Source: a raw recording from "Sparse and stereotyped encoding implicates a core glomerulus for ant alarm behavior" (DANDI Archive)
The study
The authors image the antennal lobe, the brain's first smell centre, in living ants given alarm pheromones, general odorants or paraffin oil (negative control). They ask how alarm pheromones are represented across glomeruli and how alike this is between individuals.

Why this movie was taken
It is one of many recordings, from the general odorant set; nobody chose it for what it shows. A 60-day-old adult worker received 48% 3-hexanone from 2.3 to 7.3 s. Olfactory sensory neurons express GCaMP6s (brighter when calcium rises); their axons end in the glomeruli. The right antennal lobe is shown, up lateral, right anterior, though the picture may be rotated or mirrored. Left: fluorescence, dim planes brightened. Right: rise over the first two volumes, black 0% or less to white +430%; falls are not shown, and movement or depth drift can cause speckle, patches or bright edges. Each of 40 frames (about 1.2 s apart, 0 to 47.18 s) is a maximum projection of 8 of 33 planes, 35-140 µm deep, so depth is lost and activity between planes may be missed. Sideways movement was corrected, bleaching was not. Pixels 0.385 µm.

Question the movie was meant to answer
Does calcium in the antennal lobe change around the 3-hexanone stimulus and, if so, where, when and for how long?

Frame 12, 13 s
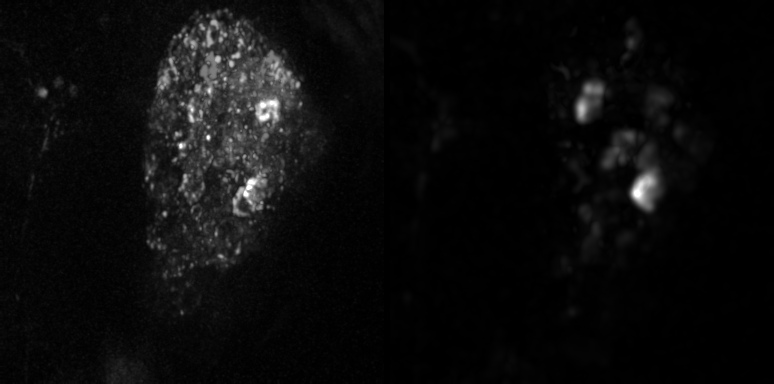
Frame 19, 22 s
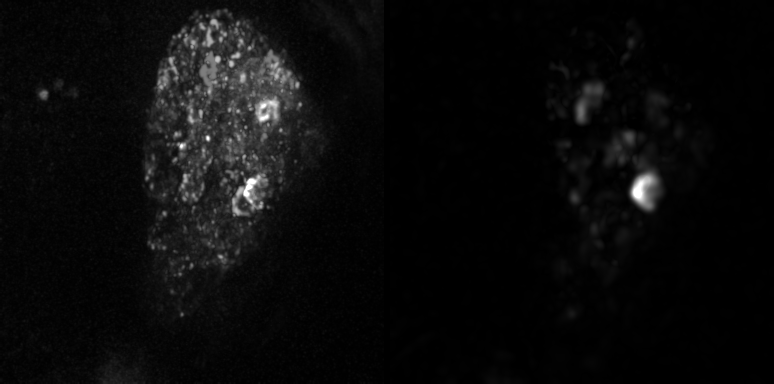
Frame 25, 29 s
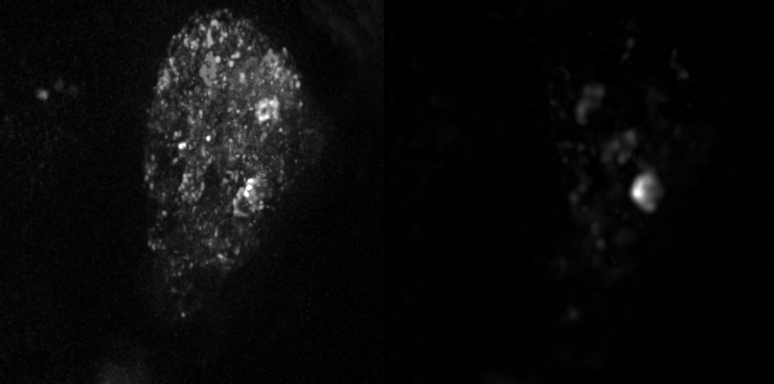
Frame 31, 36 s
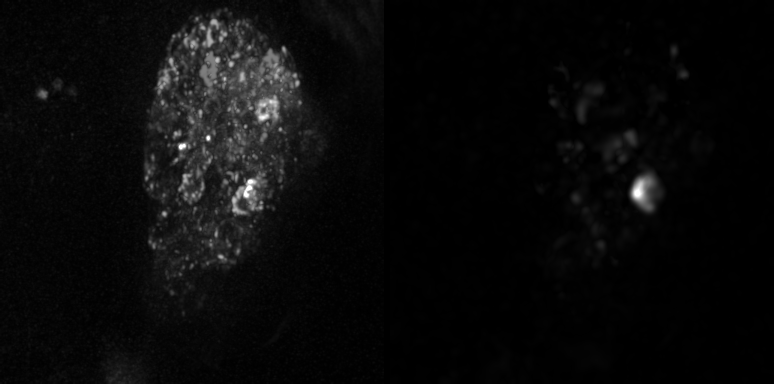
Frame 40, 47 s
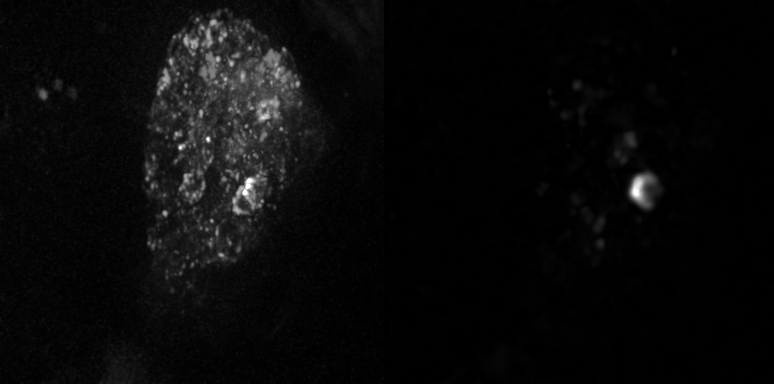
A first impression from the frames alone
An arc of sensory terminals keeps its calcium for about 40 s after the odour while the rest of the same patch fades. Seen: the patch is nearly filled at 8 s, forms a crescent by about 19 to 22 s, and at 47 s the arc is close to its 8 s level while the opposite side is dark. The kymograph band through it wavers but does not decay to baseline. Established: GCaMP6s decays over seconds or less, so sensor decay alone cannot explain this. Inference: a slow and a fast glomerulus may overlap in the projection, receptor firing may continue in one axon group, clearance may be slow locally, or the sensor may be saturated. A split inside one apparent unit would be unexpected if all its axons share one receptor.

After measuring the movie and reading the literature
Smell-input calcium stays up 40 seconds after odour
In one recording of an ant's smell centre, a small curved patch kept its calcium signal near its peak for 40 seconds after a 5-second puff of 3-hexanone while the tissue touching it faded, but a second trial in the same ant did not show this.

Limits first. The persistent arc was seen in 1 of 2 3-hexanone trials of this ant. The other trial (15994377) had no persistent pixels among 5,280 that responded. Only a maximum projection of 8 planes was available, without a calcium-independent marker or paraffin trial. Projection over depth could have made two units look like one, and a small depth change could have inflated the plateau.

Within the main movie the observation holds. Sensory axons answer a 5 s puff of 48% 3-hexanone in several patches. In the strongest, the crescent reads 361% at frames 8-10 and 408% at 37-40, while the adjoining core falls from 406 to 156%. Pixels that never reach the display ceiling agree, and raw fluorescence of the crescent ends at 1.9 times its frame 3-4 level while the fading side returns to 1.02. It is the only one of six response peaks that does this. The slow time course keeps rising until about 22 s, well after the odour ends.

Movement is small but not absent. There is a step at frame 3, when odour starts, and the arc's later wobble tracks how like the baseline the nearby structure is (r = -0.67). Yet that structure returns to a match of 0.81-0.84, as good as at frames 5-7, while the arc stays at about twice baseline. A depth artefact alone is therefore less likely than a real response, at about 20%.

The best reading, at about 60%, is a slow unit overlapped by a fast neighbour. Two time courses describe most of the patch, and in another ant (16004112) a complete ring at nearly the same picture position stays lit to 289% at frame 40. That support is weak: nearby structure changes just as the ring lights, and the match between ants is inferred. A split inside one glomerulus is not excluded, since decay is graded across the patch, but nothing favours it. With propionic acid the area in this ant stays dark. The cause of the slow decay, at the receptor, in firing or in clearance, is untested.

The dataset's own paper could not be opened. The nearest paper opened, PMC11265976 from the same laboratory, says 3-hexanone responses in glomerulus PG_b decline more slowly in 60-day-old than in young ants. Slow, neuron- and odour-specific responses are known in flies, and high odour intensity prolongs them. What is left as new is one long example, unmatched to a named glomerulus and not repeated cleanly.

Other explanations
1. Depth step or tilt at odour onset that keeps a brighter piece of tissue in view (about 20%, alone or inflating the plateau). For: step at frame 3, r = -0.67, unit structure change (0.33), 5-fold brightening of dim planes, sustained signal in 16004112 also follows a structure change, not repeated in the same ant. Against: rise is graded over frames 4-8 and follows the odour; nearby structure returns to 0.81-0.84 while the arc stays bright; the adjoining side decays normally.
2. Split within one glomerulus (about 12%). For: graded decay and a single ring-like early outline. Against: axons of one receptor are expected to behave alike (established knowledge); the ring in 16004112 persists all round (0.56-0.91).
3. Indicator saturation as main cause (about 5%). Against: signal still rises after frame 8.
4. Display clipping (about 3%). Against: never-clipped pixels agree.
5. Odour lingering in the air: cannot alone explain decaying neighbours, but may act through one sensitive receptor, within the main explanation.

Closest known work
Nearest: PMC11265976 (opened): same line, odour, dose, age; slower decline of the 3-hexanone response in one glomerulus of old ants. Left as new: one example of a plateau near peak to 40 s beside a decaying response, not matched to PG_b.
PMC5960692 (opened, passages): fly sensory axon calcium can outlast a 10 s odour, differing by glomerulus and odour.
PMC5696509 (opened, passages): fly antenna, slow responses not back to baseline within a 15 s recording, dependent on neuron-odour pair.
PMC4994068 (opened, passages): high odour intensity prolongs fly sensory activity after offset, over seconds.
PMC2841603 (opened, passages): ant Camponotus, some glomeruli with prolonged tonic response; projection neurons, 1 s odour.
PMC8270923 (opened, passages): two presynaptic sensitivity profiles inside single Xenopus glomeruli; sensitivity, not decay.
PMC6581506 (abstract only): fly terminal calcium sustained on long timescales.
PMC6265328 (abstract only): microdomains with distinct responses rare in OMP+/- mouse glomeruli, frequent in OMP-/-.

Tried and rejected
Clipping: rejected as the cause by unclipped pixels. Sideways drift: rejected, 0.25 px or less for the lobe. Depth change: NOT fully rejected. Baseline step at frame 3: effect remains with frames 3-4 as baseline. dF/F wobble against movement proxies: r = -0.21 in one test, raw F r = -0.67 in a better local one; the second is counted. The local 'low-response' mask in 16004112 still includes weak responses, so its structure change is not purely movement. First late/early mask was circular; repeated with fixed boxes, sectors and NMF. One NMF run failed on an indexing error. 15990813 discarded for movement. Late spots in the propionic acid movie discarded: whole-lobe speckle step at about frame 14. Second late unit in 16004112 discarded: it swings between 80 and 294%.

